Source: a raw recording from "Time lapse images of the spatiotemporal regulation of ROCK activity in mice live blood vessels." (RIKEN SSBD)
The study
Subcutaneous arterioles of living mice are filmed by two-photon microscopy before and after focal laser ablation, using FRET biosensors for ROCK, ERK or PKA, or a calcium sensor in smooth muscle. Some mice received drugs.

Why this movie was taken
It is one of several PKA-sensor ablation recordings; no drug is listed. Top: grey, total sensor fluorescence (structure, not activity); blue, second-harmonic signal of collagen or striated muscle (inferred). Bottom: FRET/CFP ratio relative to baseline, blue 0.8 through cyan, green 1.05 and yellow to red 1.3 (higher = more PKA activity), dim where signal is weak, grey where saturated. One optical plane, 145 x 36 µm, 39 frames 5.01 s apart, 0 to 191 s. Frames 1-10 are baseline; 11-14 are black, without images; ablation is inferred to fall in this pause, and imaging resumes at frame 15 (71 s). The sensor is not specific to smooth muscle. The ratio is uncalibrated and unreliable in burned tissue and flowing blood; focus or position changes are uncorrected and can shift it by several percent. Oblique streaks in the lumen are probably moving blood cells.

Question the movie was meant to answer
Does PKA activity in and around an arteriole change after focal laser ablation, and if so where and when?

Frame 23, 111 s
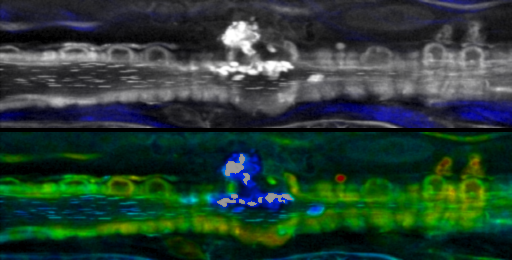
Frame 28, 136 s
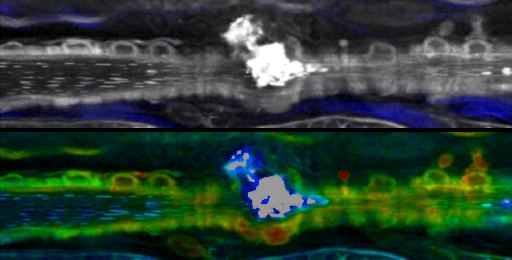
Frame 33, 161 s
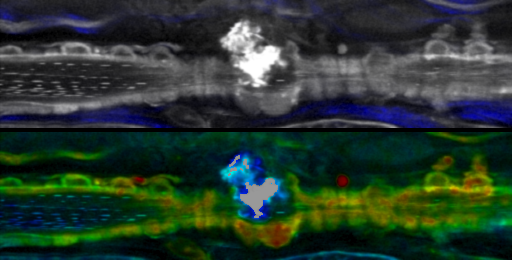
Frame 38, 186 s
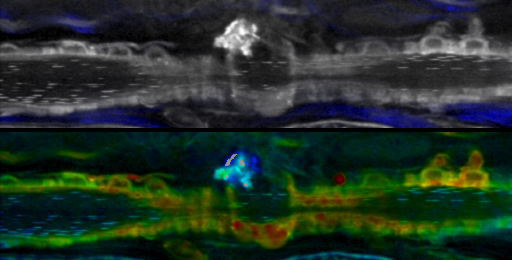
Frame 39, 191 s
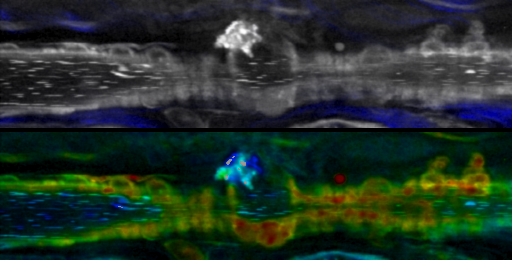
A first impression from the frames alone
The downstream wall keeps a high ratio even after it widens, so wall thickness alone does not explain it. Seen: at 181-186 s the vessel past the wound opens to about 17-19 µm with a clear lumen, much like the wider side. Its walls still read about 1.15-1.2 in places, while most of the wider side stays near 1.1. The notes suspected that narrowing and grazed wall raise the ratio, yet here a similar width goes with different ratios. Inference: if flow comes from the wider side, mediators released at the wound or plug (prostaglandins, adenosine) would be carried this way and could give a PKA rise biased downstream. Caveat: this end already tended to read higher at baseline, at 35-40 s, and at 70 s.

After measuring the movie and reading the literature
Raised PKA signal is not downstream-biased
After a laser wound the arteriole wall's PKA-sensor signal rose by about 5-15% on both sides and on average stayed up during one brief reopening, but once each stretch of wall is compared with its own starting level the two sides match, so this movie shows no special downstream effect.

An arteriole wounded by a laser narrows on both sides, forms a plug, and in this movie reopens past the wound when the plug washes away. The first reader saw that the reopened wall kept a high PKA-sensor ratio while an equally wide stretch on the other side read lower, and suggested mediators carried downstream. The decisive tests of cause, a phosphorylation-dead sensor and drug block, cannot be run here.

The side difference fails its own test. The far-right top wall, with its round perivascular cells, was already about 5% high before the wound. Dividing each piece of wall by its own baseline removes the contrast in both walls: the side effect is about 0 +/- 0.012 with distance included, and -0.005 +/- 0.016 with width included. The fit recovers an artificial 5% shift and detects the visible asymmetry of another movie. Over twelve settings the near right is 0-4% above the near left, while the widened far right is 1-4% below the far left. Small right excesses do occur at frames 15-18 and, in the bottom wall, 30-33.

The other half holds weakly, from one event. Flow very probably runs left to right, since the plug slides right and streaks lean the matching way. The right side reopens to 17-19 um, mainly at one frame. Averaged over frames 37-39, 7 of 8 right bins widened and only 1 of 14 bin-walls lost more than 0.02; at the widest frame alone 6 of 16 did. Sensors may also relax too slowly for a 5-15 s test (inference). So narrowing alone is unlikely to hold the ratio up, but it is not excluded as a contributor.

What remains in this movie is a gradual rise of roughly 5-15% on both sides, fading over about 70 um; that fading is not seen consistently in the other movies. A cell below the vessel stays flat, but two stromal patches rise and the wall dims by about 30%. The single optical plane, display decoding and uncorrected focus could therefore have produced part of the rise, and local baseline offset did produce the asymmetry.

Other recordings do not rescue a downstream rule. In 200626_004 the right gains about 9-10% more, with probable rightward flow, but a separate vessel there rises equally and began before the wound. In 200522_003 the right is 3-4% higher while post-wound streaks lean the opposite way, and many bins fall on widening. In 200706_07 the scale clips.

The source paper was not found. The nearest paper opened, PMC7383902, concerns PKA in platelets and other cells. Nothing verified here is new.

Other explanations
1. Blood-borne mediator biasing PKA downstream (first reader). For: flow is very probably left to right (plug centroid x 272 to 297 between f35 and f36, gone at f37; streak lean agrees); small right excesses at f15-18 and f30-33 (bottom) and 0-4% in the near wall. Against: no side effect at the end in either wall, and the widened far end is lower, not higher. About 7% in this movie.
2. Width or grazed wall alone sets the ratio. For: across positions fold correlates with narrowness (bottom r = -0.63); 6 of 16 bin-walls fell at the widest frame; many bins fell on widening in 200522_003. Against: averaged over f37-39 only 1 of 14 fell; with distance in the fit the width term changes sign; all 10 widening bins of 200626_004 rose. About 10% as sole cause, likely as a minor contributor.
3. Focus, plane or bleaching shift. For: 30% dimming, stromal changes, 2-4% top-wall creep before the wound. Against: the cell below stays flat, and the rise is graded with distance. About 20% as a major contributor.
4. Slow sensor reversal. The reopening lasts only about 5-15 s, so a held ratio is expected whatever the cause. Compatible with the best explanation; it makes the reopening a weak test (established knowledge of kinase sensors, not measured here).

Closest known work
- PMC7383902 (opened in passages), the nearest: review of two-photon FRET-biosensor mice. Same: PKA-biosensor mice and, citing Hiratsuka et al. 2017 (not opened; a check did not find it in PMC), PKA activation in platelets during thrombus formation. Differs: in the passages read the signal concerns platelets, neutrophils and tumour endothelium, with nothing on arteriolar wall upstream versus downstream of a wound.
- PMC4196583 (opened in passages): intravital cGMP FRET with vessel diameter, using a moving mask for wall motion. Same: wall ratio followed with diameter. Differs: cGMP, nitric oxide donors, no focal wound.
- PMC11406265 (opened in passages): focal two-photon capillary injury gives upstream constriction, from 10 min in awake mice. Differs: brain capillaries, diameter only, no kinase sensor.
- PMC13616743 (abstract opening only): arteriolar cGMP FRET in vivo.
Left as new: nothing verified. The asymmetry that would have been new is not there.

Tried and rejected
- Automatic streak-slant flow direction: first version dominated by fixed structure; second gave low correlations in 200706_07 and at 200626_004 baseline. Direction is relied on only in the main movie, where the moving plug agrees.
- Width tracing of the far-right wall is biased by round cells outside the top wall and fails at one baseline point (13.1 um at f5). In 200522_003 some early widths (about 7-9 um) may be mistraced, so its 'widening' counts are rough.
- 200706_07: red on both sides clips at 1.3 and several bins lose all valid pixels, so its side coefficients, which disagree between walls (+0.06 top, -0.17 bottom), are not interpretable.
- 200626_004 baseline walls are partly saturated.
- Raw-ratio comparison: small top-wall right excess that vanishes on baseline correction.
- A general fall of the rise with distance from the wound: holds in the main movie only.

